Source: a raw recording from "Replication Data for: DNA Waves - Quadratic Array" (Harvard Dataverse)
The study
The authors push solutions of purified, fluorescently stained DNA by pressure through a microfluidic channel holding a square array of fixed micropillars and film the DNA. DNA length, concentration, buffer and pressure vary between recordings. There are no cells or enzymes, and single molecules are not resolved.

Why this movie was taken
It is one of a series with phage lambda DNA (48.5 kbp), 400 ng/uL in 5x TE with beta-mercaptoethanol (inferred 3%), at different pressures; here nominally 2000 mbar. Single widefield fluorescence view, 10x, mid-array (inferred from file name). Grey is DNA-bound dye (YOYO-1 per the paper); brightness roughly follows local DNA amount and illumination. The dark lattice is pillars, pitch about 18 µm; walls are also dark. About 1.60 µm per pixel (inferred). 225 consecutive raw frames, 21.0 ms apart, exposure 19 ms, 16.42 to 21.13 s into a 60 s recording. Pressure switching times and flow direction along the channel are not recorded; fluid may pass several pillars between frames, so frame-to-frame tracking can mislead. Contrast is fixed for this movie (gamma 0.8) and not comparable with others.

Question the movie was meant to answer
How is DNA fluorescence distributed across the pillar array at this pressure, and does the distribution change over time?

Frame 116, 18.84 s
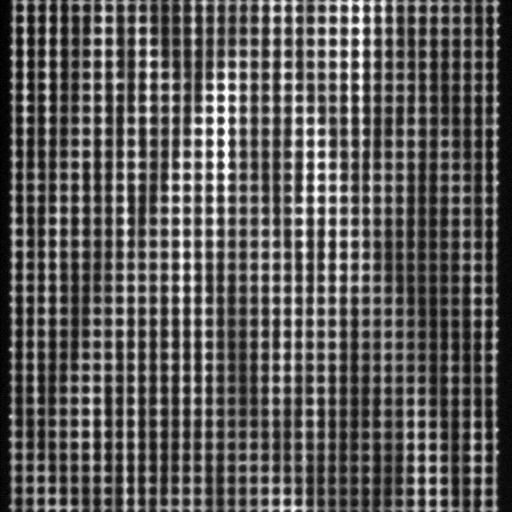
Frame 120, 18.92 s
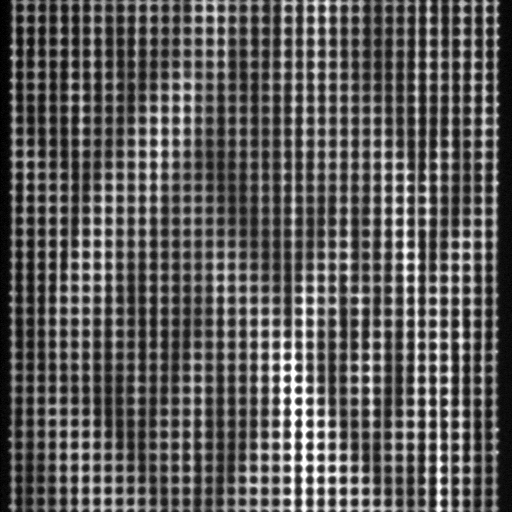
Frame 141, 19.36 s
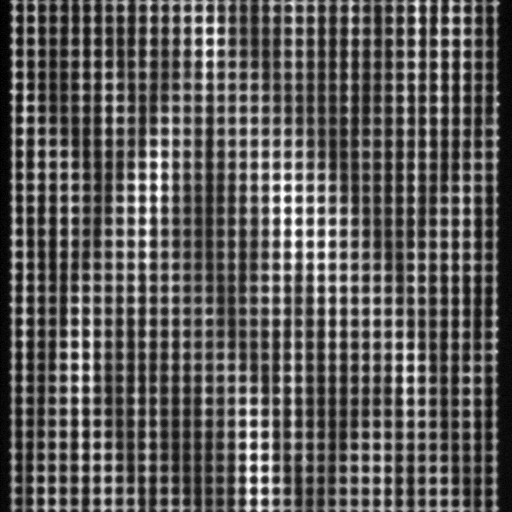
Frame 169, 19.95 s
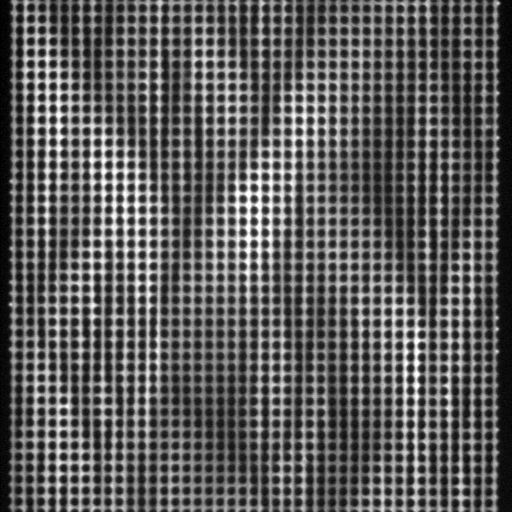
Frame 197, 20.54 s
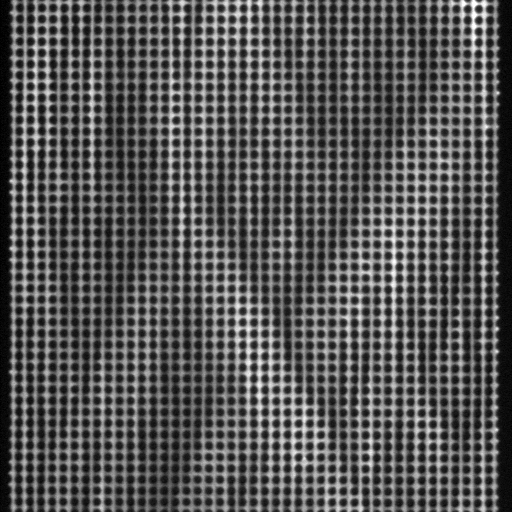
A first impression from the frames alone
Moving zones gain or lose DNA signal in about 0.04-0.13 s, far faster than coil relaxation. Seen: a weak streak becomes a dense knot in about 0.13 s while staying in nearly the same lanes. An arm almost vanishes in about 0.04 s, although carriage at the usual speed would leave most of it in view. Established: a well-mixed parcel of incompressible fluid should keep its DNA concentration unless DNA moves relative to solvent, fluid from other depths or lanes replaces it, or dye brightness changes. The relaxation time reported for related lambda DNA is 1.43 s. Inference: slow stress-driven migration of DNA through solvent looks too slow for changes this quick. Exchange in depth, exchange between lanes and pillar wakes, or a dye response to stretching may be involved. The word 'redistribution' in my notes leaves this unresolved.

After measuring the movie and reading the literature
DNA bands brighten and fade within tens of milliseconds
Bright bands of DNA swept through a pillar array really do gain about 40% or lose about 40% of their brightness within 0.04 to 0.13 s, but this widefield movie cannot say where most of that DNA signal comes from or goes, and steady carriage at the band's own speed does not explain it.

Concentrated lambda DNA driven through a square pillar lattice forms oblique bright bands that sweep along the channel. The first reader noticed two that change brightness much faster than a coil relaxes. Both changes are in the pixels: a streak rises from 1.16 to 1.66 times its local mean in 0.13 s in nearly the same lanes, and an arm falls from 1.25 to 0.73, mostly within 42 ms. They are tail events of a continuous spread among 2981 tracked ridges. Repeated frames, flicker and saturation are not the reason. The 19 ms exposure smears any fast jet and can exaggerate an arm's disappearance.

Where does the signal go? For the arm the raw frames offer a partial answer. It breaks into stripes, and in the next frame a streak two or three lanes wide lies ahead. At that step the lane budget is ordinary (14th percentile), whereas artificial deletion would be extreme (0.2 percentile). At the following step it closes only if a higher exit speed is assumed.

That single case does not generalise. With the band speed fixed, only 9 of 40 large losses and 6 of 40 large gains are balanced to within half in their own lanes, and residuals grow with the local change. Measured edge speeds do not help. The knot's source was not found. Either signal moves at speeds unlike the bands', or it is not conserved in the plane. A regression favours the first without proving it: signal changes as if transported at 64 px per frame, about twice the visible band. Growing bands or dye brightening could give the same slope.

Known biology of these flows suggests exchange between open lanes and the gaps behind pillars, where sister papers describe DNA accumulating and being shed. Here the gaps dim before the throats in 41 of 60 losses, but in 29 of 60 gains no lead beyond chance appears; at 750 mbar the counts are 19 of 31 and 15 of 32. The gaps are about 2.5 px wide and blurred. This is suggestive for losses at one pressure.

Similar events occur in the one other movie with moving bands, 750 mbar; lower pressures lack such bands. Per distance travelled the two pressures differ by 10-23%, against about twofold per elapsed time, so transit matters more than a fixed clock, though the match is not exact.

The reader is right that carriage at the usual speed fails and right to leave the mechanism open. Depth exchange and dye response remain untested. The source article was unavailable. Tracer particles, a co-dissolved inert dye and depth-resolved imaging would decide. I score it as a quantified case of known wave behaviour.

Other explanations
(a) Exchange in depth or depth-dependent speed: not testable in one widefield view; with collection from the whole depth it conserves the sum but would stretch zones. About 15% as main cause.
(b) Dye yield or emission changing with stretch or orientation: sister work shows polarisation changing with flow. For: local budgets mostly fail to close and the knot's gain is unsourced. Against: the arm's 198-199 loss is mostly offset in its own lanes and a streak appears. About 12% as main cause; not excluded.
(c) DNA migrating through solvent: no direct test. Judged too slow by inference. About 5%.
(d) The band is partly a phase wave, so the co-moving frame is not a parcel of fluid: for, effective transport 2-3 times band speed; fluid speed never measured. About 10% as sole cause, about 50% as contributor.
(e) Imaging: 19 ms exposure per 21 ms step smears fast jets over a whole step and can make an arm look as if it vanished; tracking may also misassign (NCC 0.66-0.79 for the arm in 198). Sole cause about 3%, contributor about 50%. Flicker, splice and saturation are not supported.

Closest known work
Nearest, PMC10893274 (opened): same solution, a quadratic array of similar pillars, 'periodic cycles of accumulation and shedding of DNA mass' in pillar-gap vortices. Same kind of behaviour; no co-moving gain/loss rate or signal budget in the passages read. 
PMC10603618 (opened): triangular pillars, waves with 'fairly abrupt accumulation of DNA in the vortices', vortices that mix and vanish before a wave; asks for particle tracking and study of flow normal to the device. 
PMC9611613 (opened by keyword): DNA waves in DLD arrays; no match seen. 
PMC5430809 and PMC6473764 (not opened, abstracts): elastic turbulence without pillars, and a stress-migration model.
Left as new: rates for these two events and their distribution, in this movie only.

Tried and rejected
Optical-flow continuity test: failed its synthetic control (slope -0.04, not about -1). Lane conservation as a general explanation: not supported. My first report's use of 192 px closure as evidence: withdrawn, no power (the single injected arm was at the 8.6 percentile there). General gap lead: withdrawn for gains and at 750 mbar. First guess of a 150-200 px jump: replaced by 57-63 px. Local edge speeds by block matching: sd 14-18 px, too noisy. Strict scaling with distance: rejected.

